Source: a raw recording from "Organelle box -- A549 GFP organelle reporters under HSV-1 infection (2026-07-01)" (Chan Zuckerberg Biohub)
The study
Live A549 human lung adenocarcinoma cells, each well carrying one GFP-tagged organelle marker, are filmed uninfected or infected with mCherry-tagged herpes simplex virus 1 (HSV-1) at MOI 3. Imaging is by spinning-disk confocal every 3 h.

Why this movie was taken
It is one of 16 infected fields from well B1 with this marker; 9 uninfected fields come from well A1. The collection records organelle markers with and without infection; this field was not chosen for what it shows. Top left: GFP-tagged NPM1, a nucleolus marker (maximum projection, which may not span the cells' whole depth). Top right: label-free phase reconstructed from brightfield, one plane. Bottom left: the virus's mCherry, which fills infected cells, one plane. Bottom right: Hoechst (DNA), one plane. Seven frames, 0 to 18 h after virus was added; 0.351 µm per pixel. Contrast is fixed, with gamma 0.7 for fluorescence; the brightest parts can saturate. Bleaching, drift and focus are uncorrected. Cells can move, divide or detach unseen between frames, and fields of one well may overlap.

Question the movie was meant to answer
Do NPM1-GFP distribution, cell shape, DNA staining and viral mCherry change over 18 h after virus addition, and if so when and in which cells?

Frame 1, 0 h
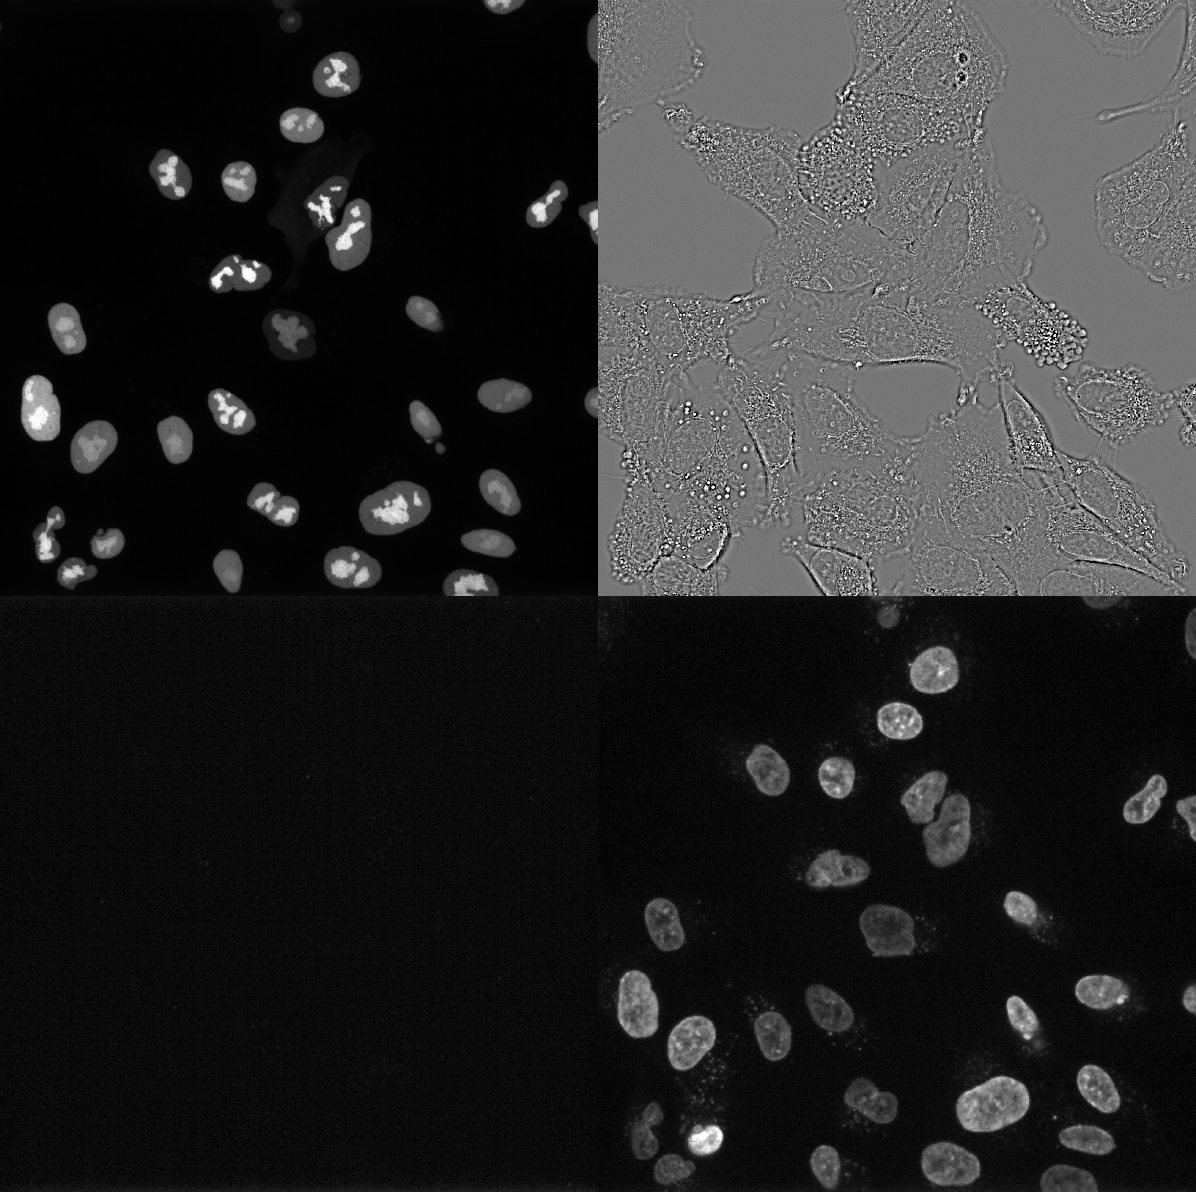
These A549 lung carcinoma cells are at their pre-expression baseline: HSV-1 has just been added, and mCherry is at background everywhere because no cell has yet had time to make viral protein. NPM1 is a histone and ribosome-assembly chaperone that concentrates in the outer granular component of the nucleolus, where late pre-ribosome assembly occurs, and exchanges rapidly with the nucleoplasm. Here NPM1-GFP fills lobed, often branching nucleoli over a dimmer nucleoplasmic pool, as expected if ribosome production is active.

The cells already differ. Some nuclei have sharply bright nucleoli, while others hold NPM1 almost evenly through the nucleoplasm, probably reflecting expression level, cell-cycle stage or stress. One cell also has faint cytoplasmic signal. Several nuclei are lobed or carry small satellite bodies, likely micronuclei, and one small nucleus is Hoechst-bright, perhaps condensed. Such features later cannot automatically be blamed on virus. Most cells are flat and spread, though a few are granular or blebbed at their margins.

HSV-1 replicates its DNA in the nucleus, and in other work its replication compartments push host chromatin outward and disperse nucleolar proteins. The experiment asks whether NPM1 leaves nucleoli as individual cells turn on mCherry.

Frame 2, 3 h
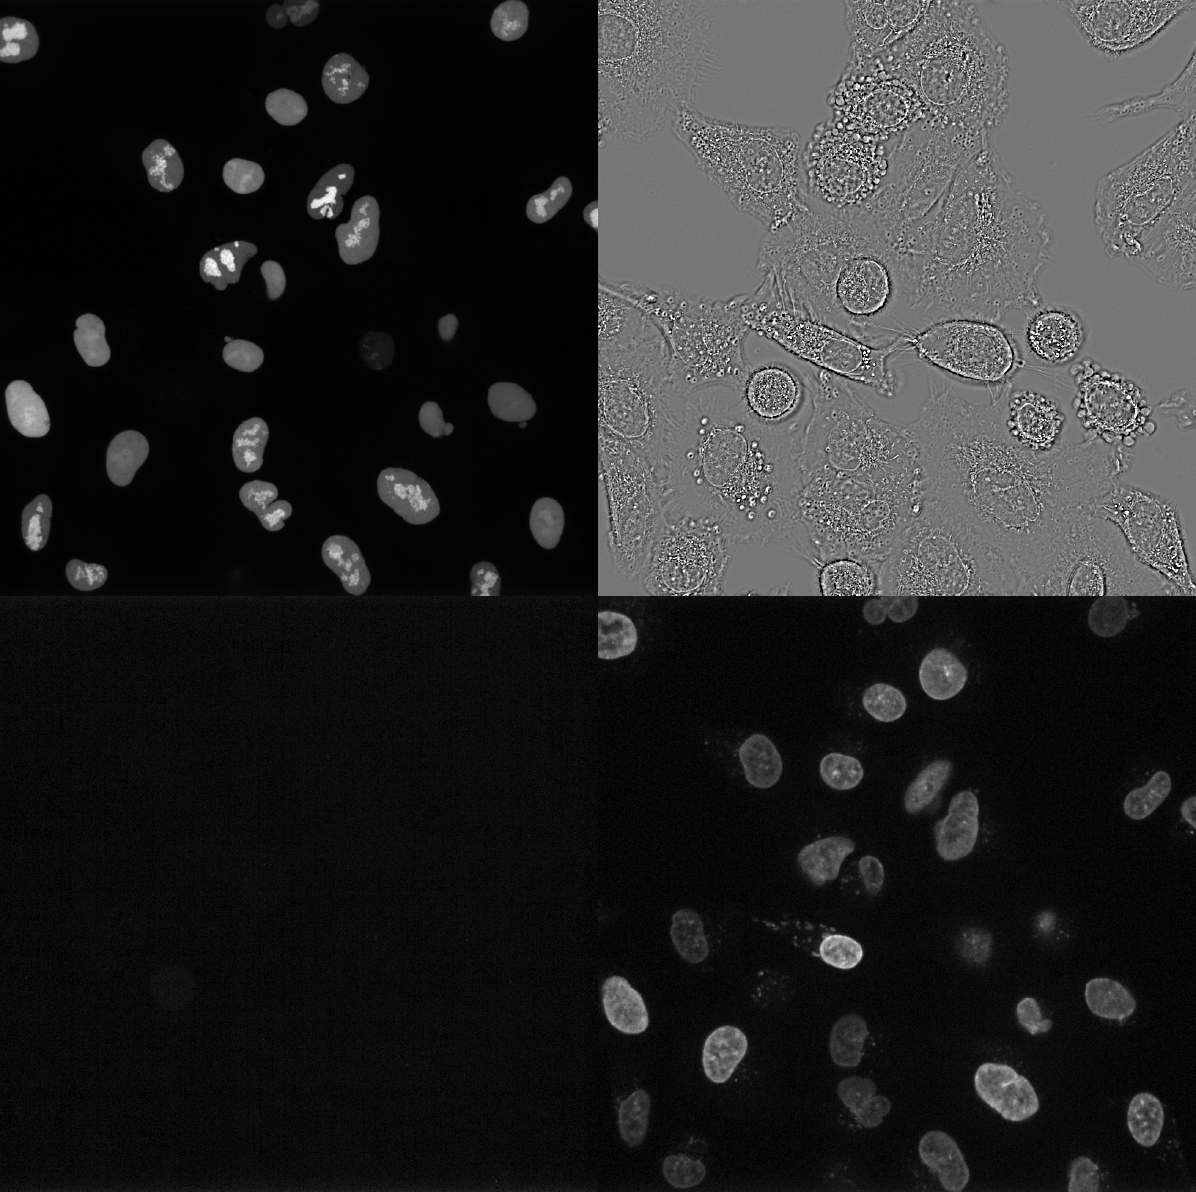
NPM1 is leaving nucleoli for the nucleoplasm in most cells, well before the mCherry reporter is clearly on. Branched, solid nucleoli have become thinner, granular and fragmented, and several nuclei that started with weak contrast are now almost uniform. Of 19 nuclei that can be followed from 0 h, 16 lost NPM1 contrast and none gained it. Only 2 of 43 followed in three uninfected fields did so over the same 3 h, so bleaching, Hoechst or imaging stress is not a sufficient cause. Two neighbouring nuclei keep bright, compact nucleoli, so the response differs between cells.

In other work, HSV-1 redistributes B23 (NPM1), which involves the viral protein UL24, and UL24 alone can do it (PMC3019417). This movie does not show which viral product acts so early, and an effect of the inoculum itself, or a difference between wells, remains possible.

Several cells have also rounded or retracted, some with blebs, while cells in the uninfected fields stay spread. Their nuclei show no condensed chromosomes where they can be resolved, which favours loss of adhesion over mitosis. One rounded cell has barely detectable mCherry, possibly autofluorescence. Hoechst still fills most nuclei without clear chromatin margination, so replication compartments are not yet evident.

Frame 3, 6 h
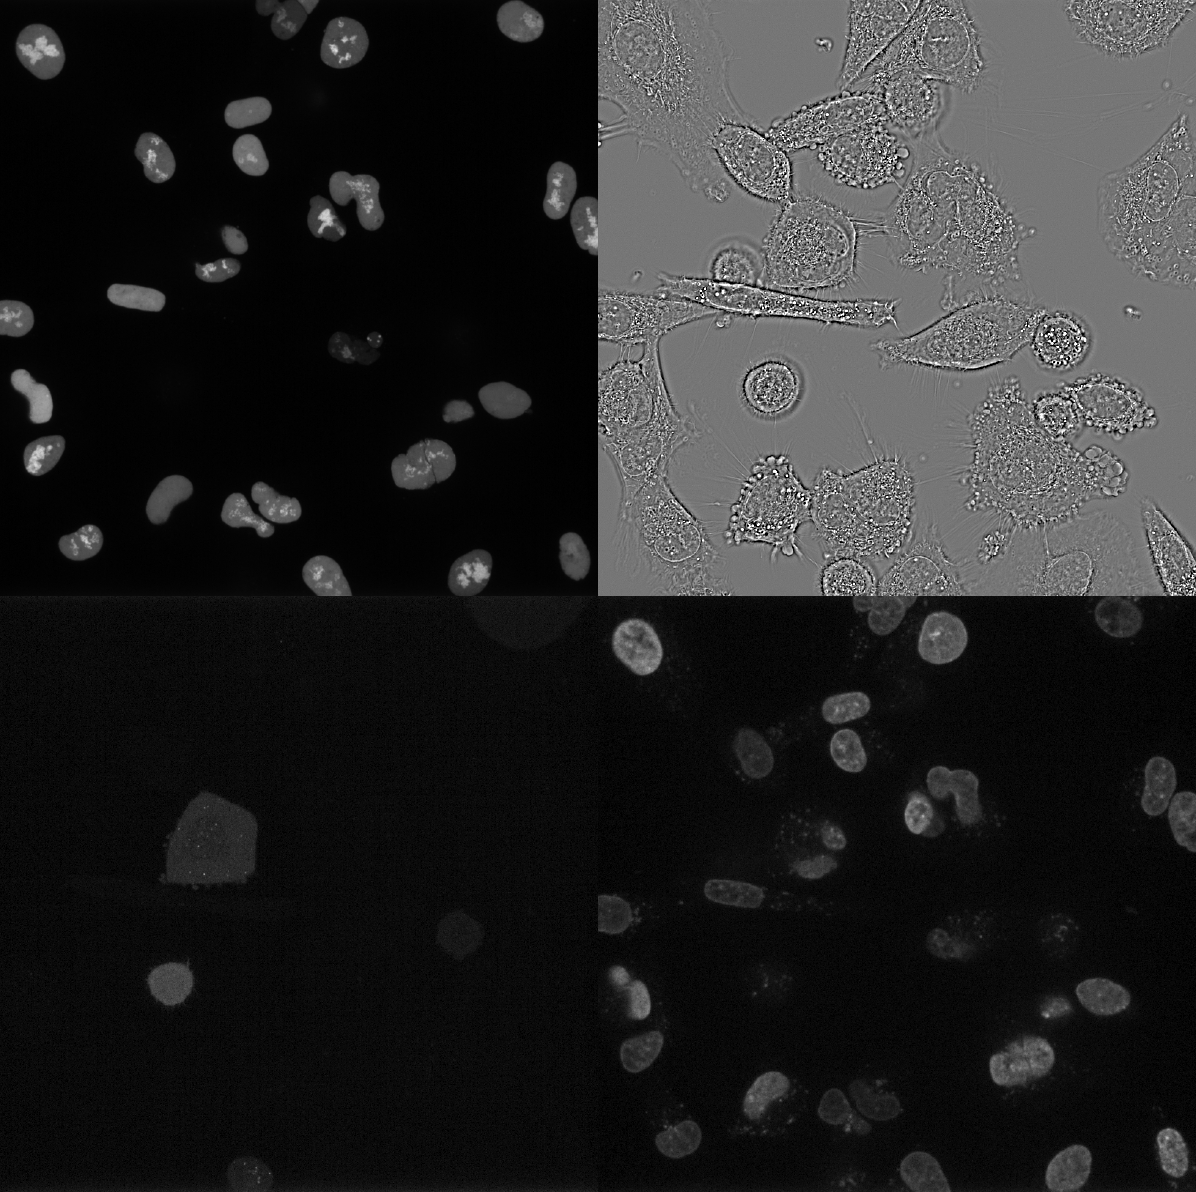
HSV-1 has begun making reporter protein, but only in some cells. mCherry now fills a polygonal spread cell and several rounded ones, with faint signal in an elongated cell and a broad cell at the field edge. The rounded cell that was barely detectable at 3 h is clearly brighter, so its early signal was probably real expression rather than autofluorescence.

mCherry level does not track NPM1 loss simply: many nuclei without detectable mCherry have sparse, granular nucleoli or nearly uniform NPM1, while the rounded positives show little or no NPM1-GFP to assess. Of the two nuclei with compact nucleoli at 3 h, one has thinned markedly and appears to lie in the polygonal positive cell; the other keeps a bright, narrower core.

Cells are also contracting, leaving wider gaps and fine retraction fibres. Several nuclei have become bent, constricted or cleft, probably through altered cytoskeletal forces or a weakened lamina. Hoechst still shows no clear chromatin margination.

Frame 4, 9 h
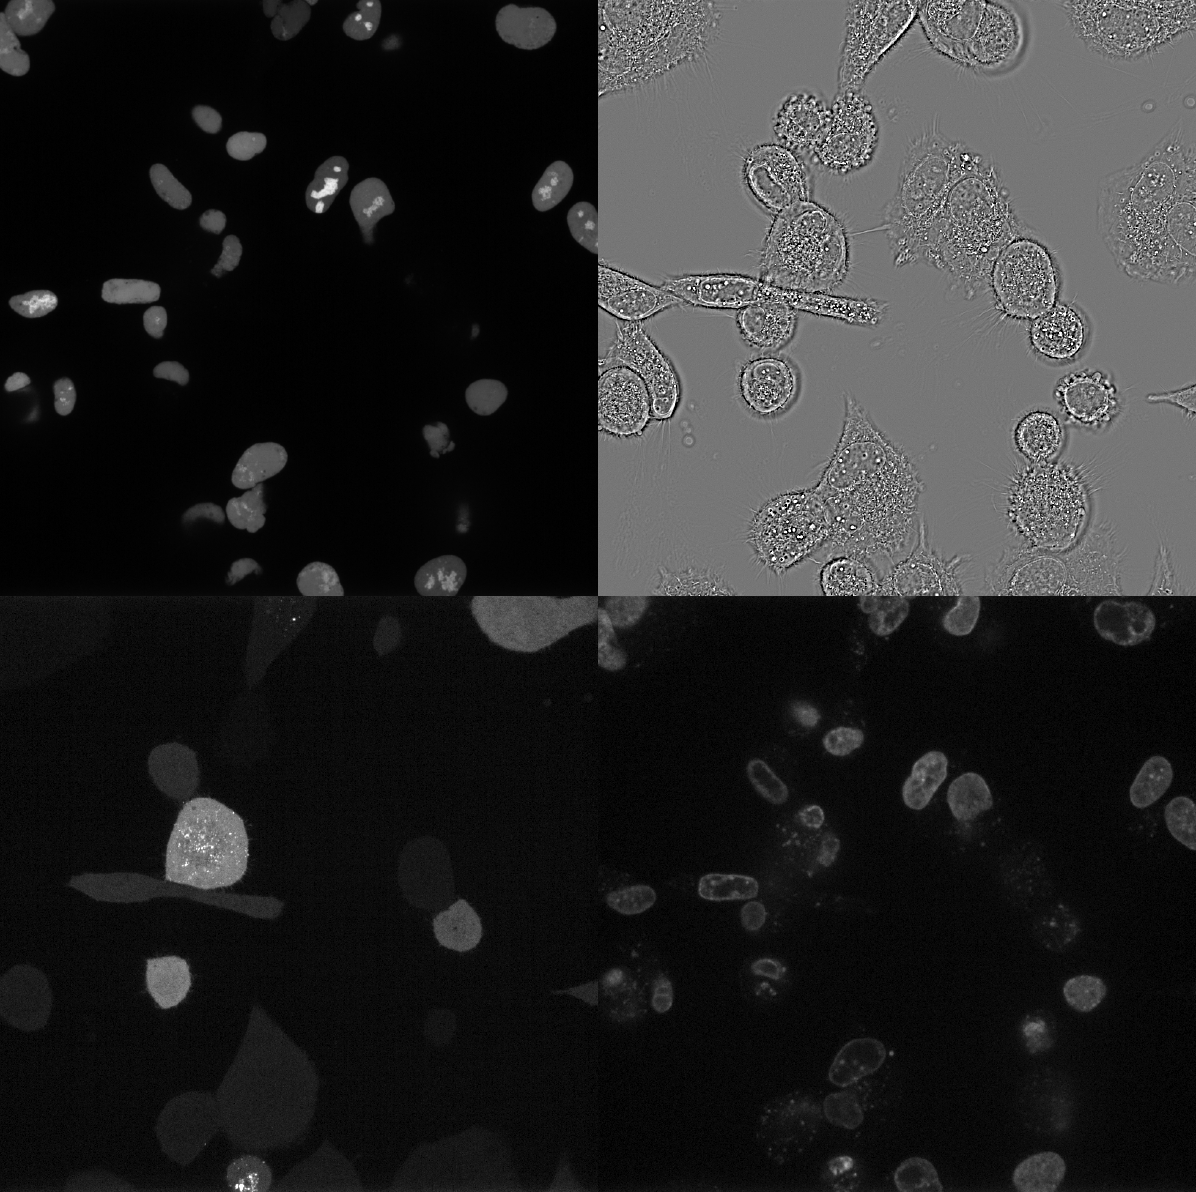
HSV-1 gene expression has spread and intensified, and the nuclear signature of viral replication is now visible. mCherry has strengthened in the earlier positives and appeared in many others. The formerly polygonal cell is much brighter, partly rounded and full of mCherry puncta of unknown identity.

In the elongated cell, a rounded neighbour and the large positive cell at the field edge, Hoechst has drawn into a rim around darker interiors. This suggests that expanding replication compartments are pushing host chromatin to the nuclear periphery. NPM1 is nearly uniform in these nuclei, and the formerly polygonal cell has lost its residual bright nucleoli.

NPM1 loss now tracks infection better than at 6 h: the brightest nucleolus lies in an mCherry-negative spread cell whose chromatin still fills the nucleus. The link is imperfect, because a blebbed cell without clear mCherry has uniform NPM1, while a faintly positive spread cell retains granular nucleoli. Uniform NPM1 alone therefore cannot identify infection; with marginated chromatin it is stronger evidence. Widespread rounding probably reflects cytoskeletal and adhesion breakdown.

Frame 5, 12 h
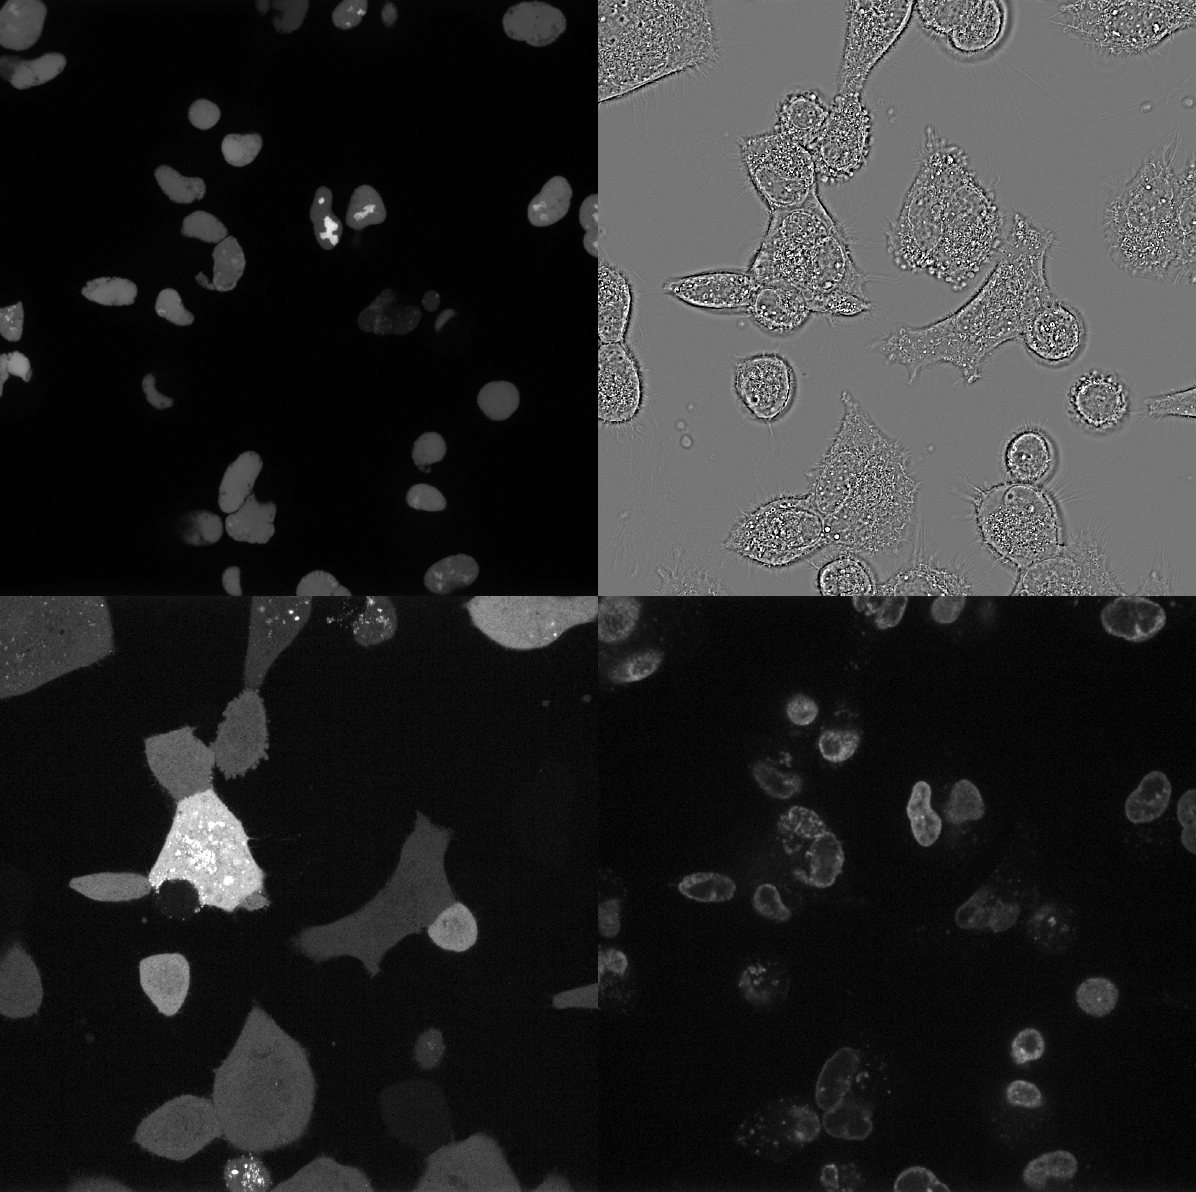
HSV-1 expression keeps spreading and intensifying, and nuclear remodelling can be seen ahead of the reporter. In a spread cell at the field margin, mCherry is barely above background, yet Hoechst has already cleared from part of the nucleus and its NPM1 nucleoli have lost contrast. The nearly dark rounded cell that notches the brightest positive likewise has a clear Hoechst rim and almost uniform NPM1. Both probably contain growing replication compartments, so weak or absent mCherry does not mean uninfected. The sharp notch also shows that reporter is not passing freely between the two cells.

Stronger expression does not finish NPM1 dispersal at one pace. The broad spread cell has brightened, its NPM1 granules have faded further and its Hoechst keeps the rim it already had at 9 h. A positive cell cut by the field edge has brightened as much but still holds patchy NPM1. By contrast, the two adjacent nuclei that keep dense NPM1 nucleoli lie in mCherry-negative cytoplasm, with chromatin still filling them. The isolated blebbed cell also remains negative with chromatin throughout its nucleus; its NPM1 was weakly nucleolar at 0 h and has been uniform since 3 h, so it says little about reporter timing.

Rounding was not always terminal: the brightest cell has flattened again, and a faintly positive rounded cell has extended broad arms. Dim NPM1 reappears in the latter, so its earlier absence probably reflected focal depth. In the brightest cell, mCherry bodies have enlarged, perhaps aggregates or vesicles.

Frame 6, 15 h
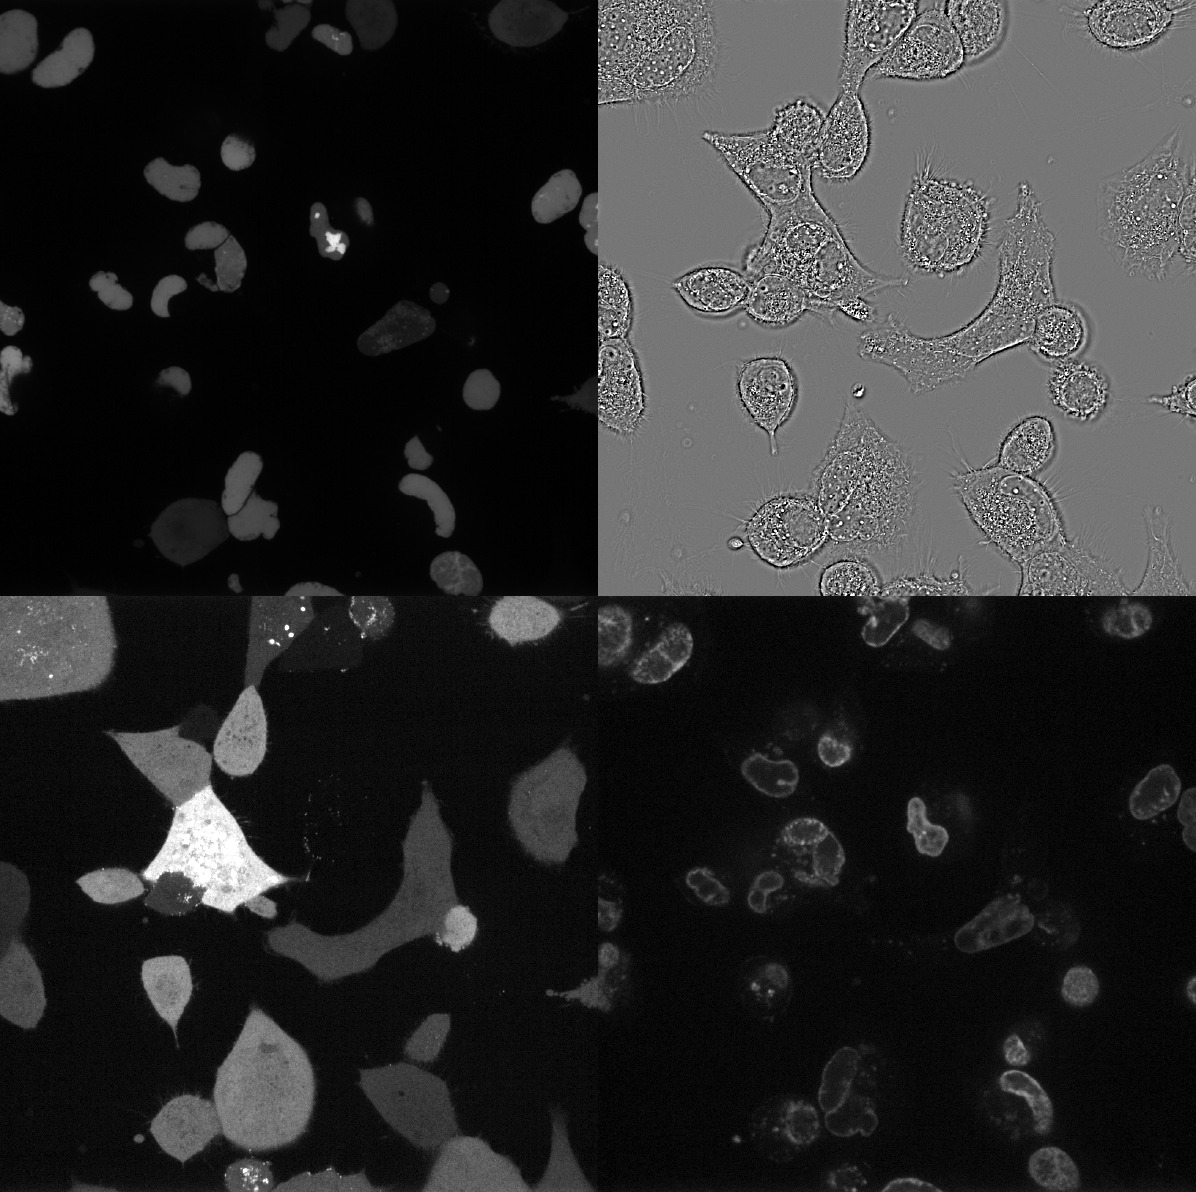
NPM1 is now escaping the nucleus as well as the nucleolus in four mCherry-positive cells, none of which showed this clearly at 12 h. In the rounded cell beside the broad spread cell and in the edge cell that had rimmed chromatin at 9 h, dim NPM1-GFP fills the whole mCherry outline, although Hoechst still marks a nucleus. A rounded, punctate cell and a retracting cell, both cut by the field edge, show the same cytoplasmic fill. This suggests a leaking nuclear envelope or failed nuclear retention; in other work HSV-1 dilates nuclear pores late in infection (PMC6584977). Mitosis is unlikely where Hoechst still outlines an interphase-like nucleus. Reporter bleed-through is also unlikely, because the brightest mCherry cell shows no such cytoplasmic GFP. Two of the four have visibly contracted since 12 h, yet all keep their mCherry, so gross plasma-membrane rupture is unlikely.

Viral expression is still recruiting cells. The spread cell whose chromatin had begun to clear at 12 h is now plainly positive, with nearly uniform NPM1 and a full Hoechst rim. Another faint cell has brightened, and its rimmed nucleus is now curved and nearly twice as large in outline. The cell notching the brightest positive is now clearly, though weakly, on, consistent with delayed infection or expression.

The apparently binucleate holdout has contracted but lacks diffuse mCherry. One nucleus keeps a dense nucleolus; the other is dim and perhaps out of focus. At 0 h cytoplasmic NPM1 surrounded mainly one of these nuclei, so two overlapping cells remain possible. mCherry puncta trace the margin, possibly released material on the surface. The isolated blebbed cell remains negative.

